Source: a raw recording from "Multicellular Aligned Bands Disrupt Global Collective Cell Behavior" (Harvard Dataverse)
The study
The authors confine cells to microcontact-printed circular collagen islands, nominally 400 µm across, on polyacrylamide gels of about 20 kPa, and study collective behaviour over hours to days. Cells are primary pig aortic valve interstitial cells (inferred from the paper; files are unlabelled).

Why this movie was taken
It is one of many islands revisited about daily; nobody chose it for what it shows. No treatment; standard medium with 10% serum. Grey is 10x phase contrast, about 1 µm per pixel (inferred). The four frames are culture days 1 to 4, at 0, 27.4, 50.8 and 80.1 h; day 1 is about 24 h after seeding. Per the paper, medium was changed every 48 h and a caspase dye, not shown, was added before imaging. Single cells cannot be followed between frames. Focus, contrast and position vary between visits; black margins lie outside the camera field. Each frame was divided by its smoothed background, then shown at one fixed contrast.

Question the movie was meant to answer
How, if at all, do the number, shape and arrangement of cells on a confined island change over days in culture?

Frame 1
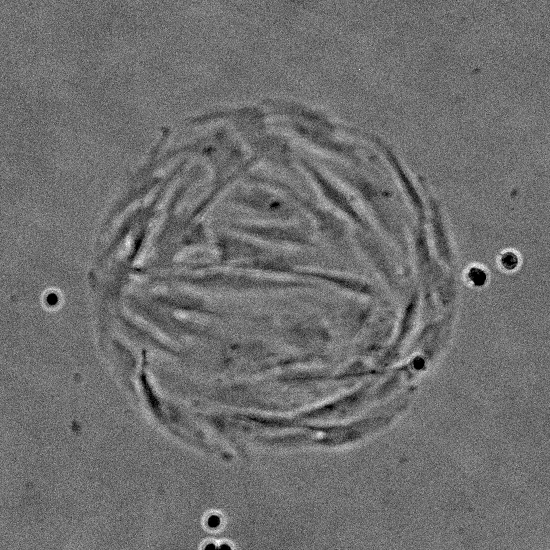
Valve interstitial cells are the fibroblast-like cells that maintain aortic valve matrix. In culture, they readily become myofibroblast-like, gripping collagen through integrin adhesions and pulling on it with actomyosin stress fibres. Here collagen is printed only on a disc, so the surrounding bare gel offers little to hold and the cells must share a fixed area. On a gel of about 20 kPa they can build substantial tension, which neighbours can pass to one another through the substrate and through cell-cell contacts. Daily visits test whether division, loss, crowding and traction change this community's number, shape and order.

About a day after seeding, the cells have already attached, spread and filled most of the disc. Those at the rim are long and thin and curve along the boundary, as expected when a cell cannot extend outward and turns along the adhesive edge. Inside, alignment is patchy: spindle cells run as chords across the middle and obliquely above it, while the lower centre holds flatter, fainter cells whose borders I cannot count reliably. The compact round bodies off the collagen are probably unattached or dead cells; another sits at the island's edge. Phase contrast alone shows neither their viability nor the cells' tension.

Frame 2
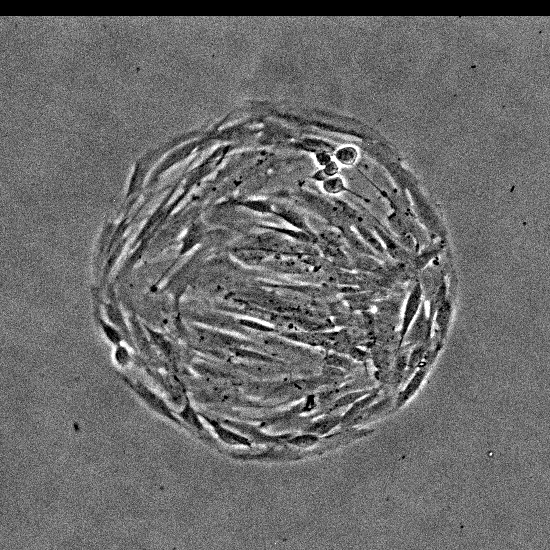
The cells have kept to the collagen disc and now pair a straight core with a curved rim. The core has gained little order: spindle cells already shared one direction there at 0 h, and they keep it within a few degrees and with the same agreement (about 0.7 in the inner disc at both visits, where 1 is perfectly parallel). The lower centre, flat and faint before, shows its parallel cells more clearly, partly because focus is sharper. The clearer change is at the left end of the core, where chords that fanned out to the edge have given way to steep, edge-following cells; the right end was steep already. Elsewhere, spindle cells in discs settle into such a pattern, with two misaligned spots between core and rim (PMC8767198). Division in serum may have added cells, but sharper focus also reveals more borders, so I would not claim a count increase.

Near the upper rim, a cluster of about five rounded bodies of unequal size has appeared, two of them near thin, partly beaded processes, and another rounded cell sits alone on the lower left rim. These cells have largely lost their spread shape; they could be detaching, dying, dividing or newly settled, and the unequal sizes make synchronous division unlikely. Dark granules pepper the interior, perhaps debris or vesicles. The loose bodies off the collagen are gone, consistent with their being poorly attached.

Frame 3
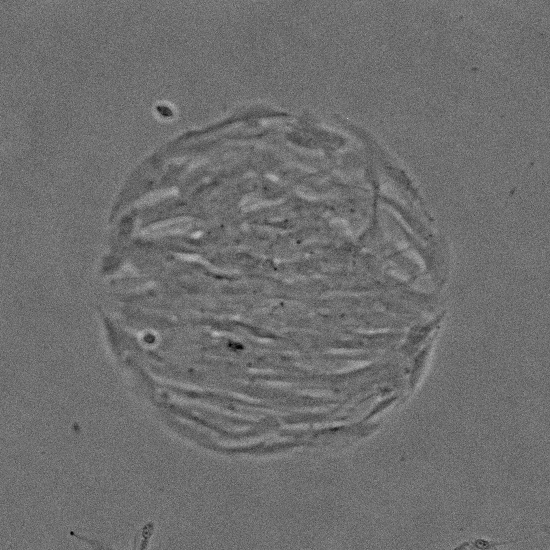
The cells have become a sheet with one shared axis, the largest gain in order so far. About three quarters of the disc now points within 20° of that axis, against about two fifths yesterday, although the axis itself has turned by only about 10°. The gain comes mainly at the two ends, where steep, edge-following cells have given way to cells that meet the boundary nearly end-on, completely on the left and partly on the right. Edge-following cells persist along the lower arc and at upper right, and one thin cell there crosses the axis steeply. In other confined spindle cells, neighbours align by contact and the curved edge forces bends towards two opposite sides (PMC8767198); traction along the shared axis may reinforce the order here. The outline is nearly unchanged, though the right end lies roughly 10 µm inside yesterday's edge, too little to call retraction at this weak contrast.

The rounded cluster near the upper rim is gone, leaving a flat, granular patch nearby. Its cells may have detached, perhaps rinsed off with a medium change, or respread. A single round body sits at lower left, about 30 µm inside the place where a rounded rim cell sat yesterday; whether it is the same cell cannot be told. Fewer granules fit clearance, but weaker contrast hides detail and prevents a cell count. Beyond the island, a few cells with thin processes have appeared, so the bare gel may not exclude every cell, and a compact refractile body lies just off the upper edge.

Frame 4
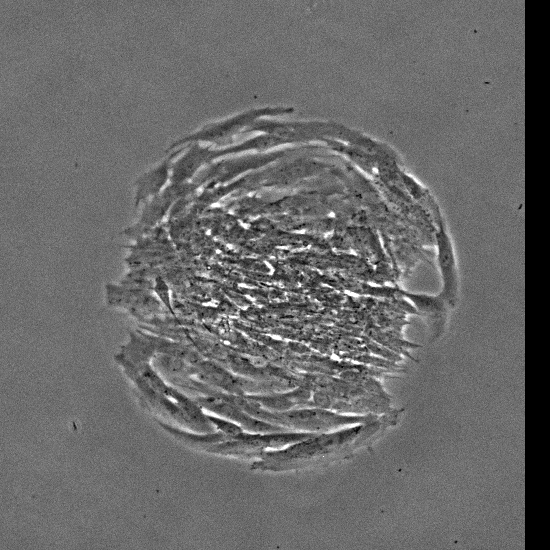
The sheet has begun to lose its hold at the two ends of its shared axis. On the right, its edge has drawn inward by about 35–55 µm from the former boundary, leaving scalloped gaps between tapered cell tips; a rim cell still arches around one opening, tethered to the sheet by a thick strand. Shallower notches, about 25 µm deep, indent the left end, while cells curving along the upper and lower arcs largely hold their places.

Concave edges slung between remaining attachments are typical of contractile sheets, and rat embryonic fibroblasts on soft supports also condense away from the edge of their printed pattern (PMC8478414). Aligned cells probably pull hardest along their length, loading adhesions most where they meet the boundary end-on. Local cell death, weakened collagen or disturbance during medium change could also open gaps, and one visit cannot show whether they opened suddenly.

The interior keeps its axis and looks crowded and granular, with at least one spindle cell crossing it near the left end, perhaps above its neighbours. Sharper contrast prevents inferring division or thickening. Of the bodies seen outside the island at the last visit, those whose places are still in view are gone, which fits poor attachment to bare gel; the place of one cell now falls outside the image.

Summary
Valve interstitial cells grip collagen through integrins and pull with actomyosin. On a printed disc they share a fixed adhesive area, so contact between neighbours, crowding and the curved edge can organise them, and tension may reinforce that order. At 0 h, about a day after seeding, cells had filled most of the disc: rim cells followed the boundary, and the core already had a dominant direction, among chords in other directions and faint, flat cells. By 27 h, the core had kept that direction without measurable gain in order, cells at both its ends followed the edge, and a cluster of rounded cells sat near the upper rim. By about 51 h (labelled 53 h) that cluster was gone, and cells at the ends had turned to meet the boundary nearly end-on, so one axis ran across most of the sheet within a nearly unchanged outline. By 80 h, the sheet had lost ground at both ends of this axis, about 35–55 µm on the right and 25 µm on the left, leaving concave gaps between tapered tips, while the upper and lower arcs largely held. Contractile pull exceeding adhesion is the likeliest reading, but force was not measured.

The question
The movie answers this partly. Arrangement is clearest: about two fifths of the disc lay within 20° of the main axis at 0 h and 27 h, three quarters at 51 h, and somewhat less again at 80 h, when gaps and granular texture may lower the figure. Individual cells were mostly elongated throughout, apart from the rounded bodies, and I see no reliable trend in their shape. The colony stayed roughly circular through 51 h, then became notched at 80 h. Cell number is not answered: borders are unclear, focus differs between visits, and neither divisions nor confirmed deaths are visible. Three other untreated islands behave similarly: each ends with a shared axis and with gaps or notches near its ends at 80 h, but their order had already risen by 27 h. The pattern is therefore not peculiar to this island, though the islands share visit times and probably handling, and daily gaps cannot show how sudden it was.

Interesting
1. The sheet retracted where cells meet the boundary end-on, sparing arcs where they run along it, and the three sister islands also have gaps or notches near the ends of their own axes. Aligned tension may overload those adhesions. Location: confident; cause: moderate to low, since handling common to all islands could trigger release. Traction microscopy, low-dose blebbistatin and frequent imaging would test it, with collagen staining to exclude lost coating.

2. The final axis resembles the direction of the cells already crossing the middle at 0 h. Fixed debris on the gel limits rotation of the view to about 2°, and on all four islands the inner-disc direction at 0 h lies within about 15° of that at 51 h, although the axes differ between islands. Early chords may therefore seed the later order. Moderate confidence with so few islands. Compare many more islands, and print a competing cue to try to turn the early axis.

3. Rounded cells at 27 h formed a tight, unequal cluster near thin, partly beaded processes, then vanished, leaving no obvious hole at 51 h. Neighbours may have closed over a local loss, or the cells may have respread. Low confidence. The undisplayed caspase channel, plus time-lapse with nuclear labels, would separate death, detachment and respreading.

